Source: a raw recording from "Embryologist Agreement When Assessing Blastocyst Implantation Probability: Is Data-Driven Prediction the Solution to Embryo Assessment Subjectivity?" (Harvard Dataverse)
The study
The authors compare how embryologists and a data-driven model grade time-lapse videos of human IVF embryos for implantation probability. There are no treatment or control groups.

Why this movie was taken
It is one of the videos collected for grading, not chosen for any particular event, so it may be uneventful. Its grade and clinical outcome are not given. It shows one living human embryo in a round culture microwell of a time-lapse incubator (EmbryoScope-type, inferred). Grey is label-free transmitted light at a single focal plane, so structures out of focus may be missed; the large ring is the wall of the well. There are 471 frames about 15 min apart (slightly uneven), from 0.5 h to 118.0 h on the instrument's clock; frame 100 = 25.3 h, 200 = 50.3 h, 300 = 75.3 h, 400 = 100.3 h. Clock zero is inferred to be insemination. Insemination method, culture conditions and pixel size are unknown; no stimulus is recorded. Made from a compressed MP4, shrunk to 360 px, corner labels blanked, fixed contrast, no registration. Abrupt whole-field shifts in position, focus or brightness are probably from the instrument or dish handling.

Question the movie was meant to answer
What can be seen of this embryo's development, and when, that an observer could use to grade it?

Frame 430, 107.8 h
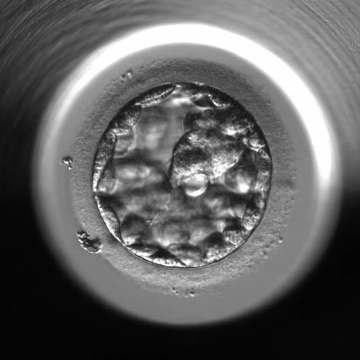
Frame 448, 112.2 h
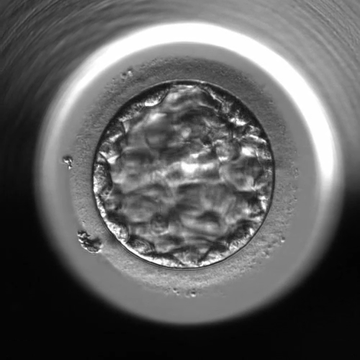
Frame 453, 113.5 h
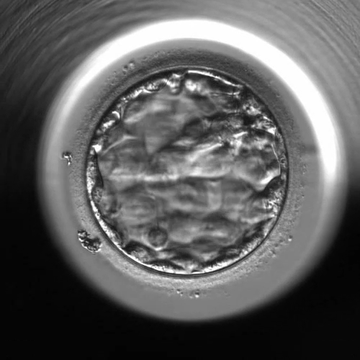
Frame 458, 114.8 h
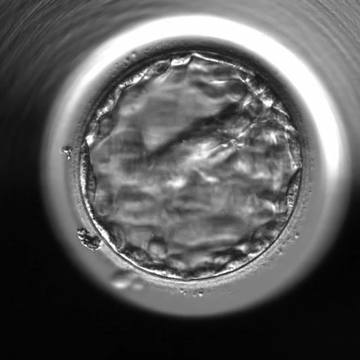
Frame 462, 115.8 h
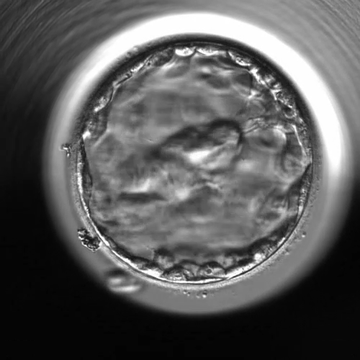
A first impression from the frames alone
Threads from the inner cell mass run back to the wall quadrant it occupied about ten hours earlier. Seen: at 107.8 h a compact granular cluster sits against one upper side wall. From 113.5 to 114.8 h a slanting granular band still merges with that wall. From 115.5 h its end is free, and by 117.8 to 118.0 h fine straight threads fan from near it to the same wall quadrant. Known: cytoplasmic strings between inner cell mass and trophectoderm occur in other expanded human blastocysts. Inference: these strings may be remnants of a former attachment drawn out as the mass slid or was pulled away, rather than new processes reaching out. The notes treat the early cluster and late threads separately; their shared location suggests the inner cell mass changes its anchoring late.

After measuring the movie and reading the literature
Inner cells leave wall, threads span the gap
In one human IVF embryo on day 5, the edge of the inner cell cluster drew back from one side of the wall within about an hour, and thin threads were seen across the gap to that same side; whether the threads are stretched remains of the old contact is not settled.

The test that matters most came out against a firm reading: the wall patch carrying the thread feet could not be recognised as the same patch before and after the retreat in any of four frame pairs. Two others cannot be done here, namely viewing other focal planes and tracing each thread to an earlier contact.

What is seen is one event in one embryo. On day 5 a granular cluster, inferred to be the inner cell mass, spans the cavity, frees its lower-left end near 106 h and lies against the upper-right wall. The embryo contracts twice, from 99 to 89 and from 92 to 88 px in radius, then expands to about 120 px. After the second contraction the cluster blurs more than the wall, so much of it lies off the imaged plane. Up to frame 460 tissue still appears to reach the wall. A free edge is then 0.33 radii from it at 461, 0.47 at 462 and 0.60 at 468, with four noisy frames among them; a kymograph shows the same retreat. Zona debris is still and in-plane turning is under 5 degrees net. Strands cross the gap at 461-462, lengthen, and form a fan with a beaded hub by 118 h. Line-like links are already there at 457-460. The same sector holds the most fine line-like structure in 21 of 21 frames, with no jump when threads appear.

So the observation is confirmed, but not the ten-hour interval: that wall was apparently still touched shortly before the gap opened. Stretched leftover contacts fit best, at about 55%. Slow rolling or refocusing that uncovers older strings remains possible, as does a mere shoulder peeling away from a mass seated elsewhere. A changed anchor is untested. The frames are single-plane, with no projection or averaging; shrinking and compression could hide threads but not create a lasting fan.

Of three other movies, one shows a similar smaller sequence, one shows the cluster shifting along the wall without visible threads, which counts against a rule, and one is too early.

The dataset record does not mention this; its paper could not be found. The nearest paper opened, PMC10366360, reports strings in most human blastocysts and proposes that early contacts are elongated as the cavity forms; PMC9366165 links strings to trophectoderm migration. Ebner 2020, unread, links them to collapse. What is left as new is the late, quick timing of one event.

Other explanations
These overlap, so the figures do not sum to one.
1. Main seat always above or below the plane and only a shoulder peeled from the side (about 50%; compatible with drawn-out strings, but removes 'changes its anchoring'). For: mass blurred after 448 and central at the end. Against: sharp and broadly at the side wall at 424-442.
2. Slow out-of-plane rolling or refocusing that reveals an older gap and older strings (about 30%). For: wall patch at the feet not recognisable across the retreat in 4 of 4 pairs; long-lag wall matches near null; line-like links before 461. Against: consecutive wall matches usually 0.65-0.8 with little rotation; fine structure stays in one sector.
3. New protrusions from mass or wall (about 12%). For: filopodia are described in mouse; 15-min sampling could miss fast growth. Against: links already present when the gap opens; no growing tip seen.
4. Image artefact (under 3%): no projection or averaging was applied; shrinking, compression and single-plane recording could blur or hide threads but would not make a fan that persists over 11 frames.

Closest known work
Nearest, PMC10366360 (opened): strings in 81% of human blastocysts by time-lapse; authors could not detect strings growing and propose they form by early cavitation or compaction and are elongated by blastulation. Same: strings as elongated earlier contacts. Differs: they infer an early origin; here a late retreat (about 115 h), after two contractions, is followed frame by frame.
PMC9366165 (opened): strings predict pregnancy; 'may be caused by the migration of polar TE cells to mural TE'. Same: strings from relative movement. Differs: no such event in the passages read.
Ebner 2020 (not opened; cited in both): links strings to spontaneous collapse by title; may contain this observation.
Salas-Vidal and Lomeli 2004 (not opened; as described in those papers): traversing filopodia in mouse.
PMC11532623 (passages read): loose inner cell mass and cavitation may separate inner cells; concerns twinning.
Left as new: at most the late, fast timing of one event.

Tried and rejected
- Wall-patch identity across the retreat: negative at the feet in 4 of 4 pairs that span it (457-460 and later pairs also run; 462-466 passes, 464-468 fails).
- Long-lag whole-wall correlation: 440-455 and 447-455 best at about 180 deg, 450-471 r = 0.02 at zero shift; no support for a fixed wall.
- Line-structure measure: no jump at thread onset and weak response to drawn lines; a first version crashed.
- Automatic circle fit at 459-471 latched on the well ring; replaced by read-off extents.
- Debris match at 465 gave 8.9 px, neighbours about 0.5: failed match.
- Dark-edge mask capped at 0.80R and scattered at 463, 464, 467, 470.
- My first draft said the inner cell mass of EYVX_1309 kept its seat; closer frames show that it shifted.
- Reader's 'about ten hours earlier': tissue still seems to meet that wall at 460, so the interval is far shorter.

